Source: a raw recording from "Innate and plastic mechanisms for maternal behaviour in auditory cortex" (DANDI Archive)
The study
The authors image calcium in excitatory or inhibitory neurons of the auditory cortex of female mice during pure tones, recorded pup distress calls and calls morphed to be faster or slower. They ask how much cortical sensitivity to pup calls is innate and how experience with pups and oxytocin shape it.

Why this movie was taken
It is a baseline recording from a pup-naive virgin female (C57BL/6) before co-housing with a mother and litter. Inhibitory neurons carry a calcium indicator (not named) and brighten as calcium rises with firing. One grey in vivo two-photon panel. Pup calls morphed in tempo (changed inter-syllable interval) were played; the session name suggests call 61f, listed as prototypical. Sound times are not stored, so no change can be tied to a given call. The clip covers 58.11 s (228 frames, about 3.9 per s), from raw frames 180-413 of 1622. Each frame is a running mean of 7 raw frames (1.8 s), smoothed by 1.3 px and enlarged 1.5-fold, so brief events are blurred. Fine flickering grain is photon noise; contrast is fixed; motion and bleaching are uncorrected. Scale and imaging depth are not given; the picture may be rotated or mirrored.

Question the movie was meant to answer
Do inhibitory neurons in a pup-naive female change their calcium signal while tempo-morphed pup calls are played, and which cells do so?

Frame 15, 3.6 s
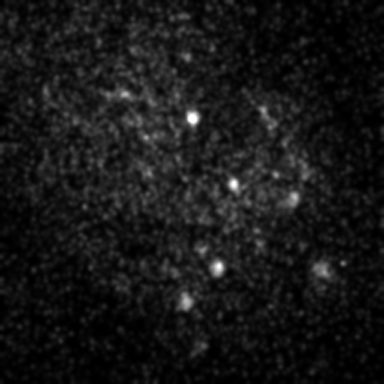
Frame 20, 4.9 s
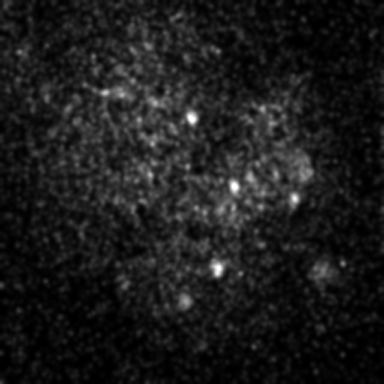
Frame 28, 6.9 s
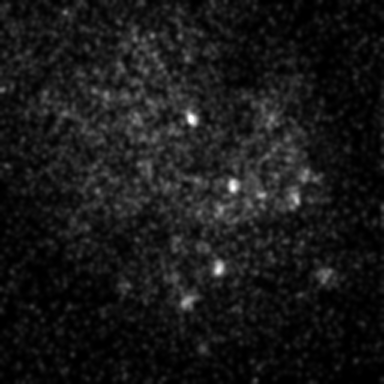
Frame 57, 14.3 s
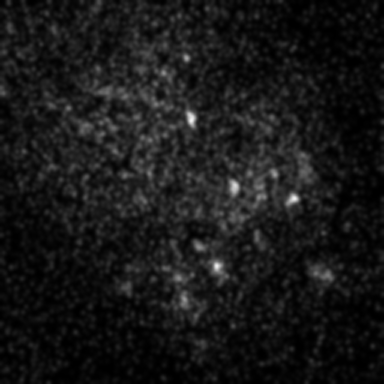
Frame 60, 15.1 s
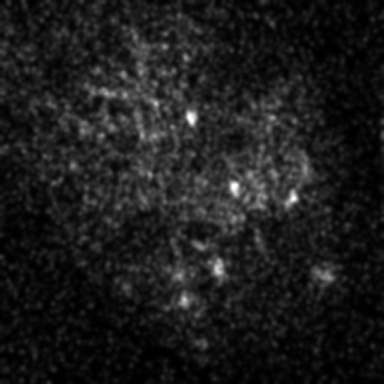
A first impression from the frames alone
Inhibitory neuropil pulses six times at a near-constant ~10 s interval in a pup-naive female. Seen: diffuse signal rises over about 1 s and falls over 2-3 s, half risen at about 4.4, 14.6, 24.8, 35.3, 45.8 and 55.6 s, with no matching rhythmic sideways shift. Known: calcium signals rise fast and decay more slowly. Inference: a repeated stimulus, most likely the calls, drives labelled dendrites and axons even before pup experience. The stored data lack sound times. Infraslow ~0.1 Hz cortical or vascular rhythms have a similar period and are a real rival, though the asymmetric shape and tight spacing favour trial-locked input. Sound-evoked arousal or movement could contribute.

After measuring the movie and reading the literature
Inhibitory neuropil pulses fit a 10-second trial clock
In one mouse with no pup experience, the mesh of inhibitory nerve fibres in auditory cortex brightened together at 11 of 12 expected times on a 10.24-second recording clock across two recordings, most likely an ordinary response to each sound trial, although the sound times themselves are missing.

What cannot be tested comes first: sound times, silence, non-call sounds, pupil and body movement are all missing, so the calls as cause are inferred, not seen.

What is seen is firm. Labelled inhibitory neuropil brightens six times in 58 s, each pulse 30-65% above the preceding trough after dark subtraction. Central tiles move together while dark tiles stay nearly flat, sideways shifts are about a third of a pixel, and thin processes brighten with the haze. The 1.8 s running mean blurs the shape but does not create the rhythm: none of 9000 simulated noise traces with the same averaging fitted a 40-frame fold as well. Six cells show no common defocus, and only one soma clearly rises beyond its surround.

The useful clue is file structure. Raw lengths of 420, 1220 and 2020 frames are 20 plus whole multiples of 40, and 1622 is 22 plus 40 times 40; 40 frames are 10.24 s. The main pulses all fall between 39.96 and 2.41 modulo 40. In a second recording of the same mouse, rec_15980669, pulses counted from that file's own start peak at the same fold frame, and lag zero is the best of 40 lags. Together 11 of 12 nominal trials in these two recordings show a rise. A free rhythm at the main movie's own best period would not arrive in phase, though a spontaneous rhythm could vary. I give trial locking in this mouse 88%.

Several measurements count against a wider claim. The four other movies give 7 of 21 trials, near the rate at other phases. One of them is the same mouse with another call set, where a 5% pulse should have been visible. The free best periods are 40.4-40.5 and 39.7-39.8 rather than exactly 40, and the agreement in phase rests on two recordings. I therefore claim nothing about naive females in general, about pup calls as against other sounds, or about experience.

Mechanism is open. Sound may act through auditory input, or through evoked arousal and movement, which drive sensory cortex elsewhere (PMC9905016); the second recording's largest event accompanies motion. Auditory drive stands near 68%.

The nearest opened work, PMC6338468, already describes field-wide interneuron neuropil bursts as pooled activity. The source abstract reports untuned inhibition in naive mice; its full text could not be opened. What is left as new is one instance in one mouse and a probable trial clock for these files.

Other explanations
1. Trial-locked arousal or small movement evoked by sound (about 18%). For: sounds evoke stereotyped movement and pupil change that explain sound-evoked visual cortex activity (PMC9905016, opened); the largest event in rec_15980669 comes with up to about 3 px motion, and shift magnitude correlates 0.61 with neuropil there. Against: no comparable shift in the main movie. Untested: pupil, body.
2. Spontaneous ~0.1 Hz neural or vascular rhythm (about 10%). For: period, free period not exactly 40, absence of lock in four movies. Against: same phase from frame 0 in two files, file lengths; a free rhythm at the main movie's own 40.4-40.6 frames, extrapolated, would miss the second movie's phase by 14-19 frames, observed 1.4, though a spontaneous rhythm need not keep a constant period.
3. Trial-locked instrument artefact such as light leak or focus jump (about 2%). Against: dark tiles nearly flat, uneven tile dF/F (10th-90th percentile 0.13-0.57), no consistent cell defocus. A z-jump is not wholly excluded without a structural channel.
4. Noise or averaging (under 1%): 0 of 9000 simulated runs matched.
5. Out-of-focus somata as source instead of processes: not excluded; thin linear processes visibly brighten in frames 60-66.

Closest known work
NEAREST OPENED: PMC6338468: GCaMP in one interneuron class (striatal cholinergic) shows field-wide neuropil bursts with fast rise and slow decay, read as pooled axodendritic spiking. Same: synchronous interneuron neuropil. Differs: striatum, other cell class, no sound trials. Left as new: only the instance in auditory-cortex inhibitory neuropil of one naive mouse, on a 40-frame clock. 
PMC7677212 (source; tried, not openable; abstract via): untuned inhibitory responses in naive females. 
PMC9905016 (opened): sound-evoked behaviour explains visual cortex activity; supports the main rival. 
PMC4460767 (opened): tone responses of VIP and PV cells in auditory cortex by patch recording under anaesthesia; no pup calls or neuropil in the passages read. 
PMC13321355 (opened): pup-call c-Fos maps; cites earlier work that time-locked pup-call activity in left A1 is seen in mothers and experienced but not naive virgins; different measure. 
PMC8387235 (opened): virgin auditory cortex pup-call responses by single units and photometry rise with co-housing. 
PMC6795264 (Cohen and Mizrahi 2015; tried, not openable): a lead only.

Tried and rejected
Noise shaped by the 7-frame mean: 0 of 9000. Additive light leak: dark tiles nearly flat. Lateral motion as cause in the main movie: weak to moderate sub-pixel correlation only. Common defocus: mixed sign across six cells. Repeated or spliced frames: none. Extending the claim to other mice or sound sets was rejected: rec_15980673 2/6 trials, rec_15980768 1/5, rec_15980812 2/5, rec_15980834 2/5; lag-0 p = 0.08, 0.99, 0.74 and 0.027 uncorrected, and lag 0 is only 5th of 40 in rec_15980834 and in rec_15980673. Sensitivity: an injected 5% pulse gave r=0.41 in rec_15980673, so its absence there is informative; an injected 10% pulse gave only 0.30 in rec_15980768 and rec_15980812, so absence there is weak evidence. Five-morph amplitude cycle: one cycle only, not usable. Tests that cannot be run here: full-length fold, sound log, silence, tones, pupil, vessel diameter, calcium-insensitive channel.

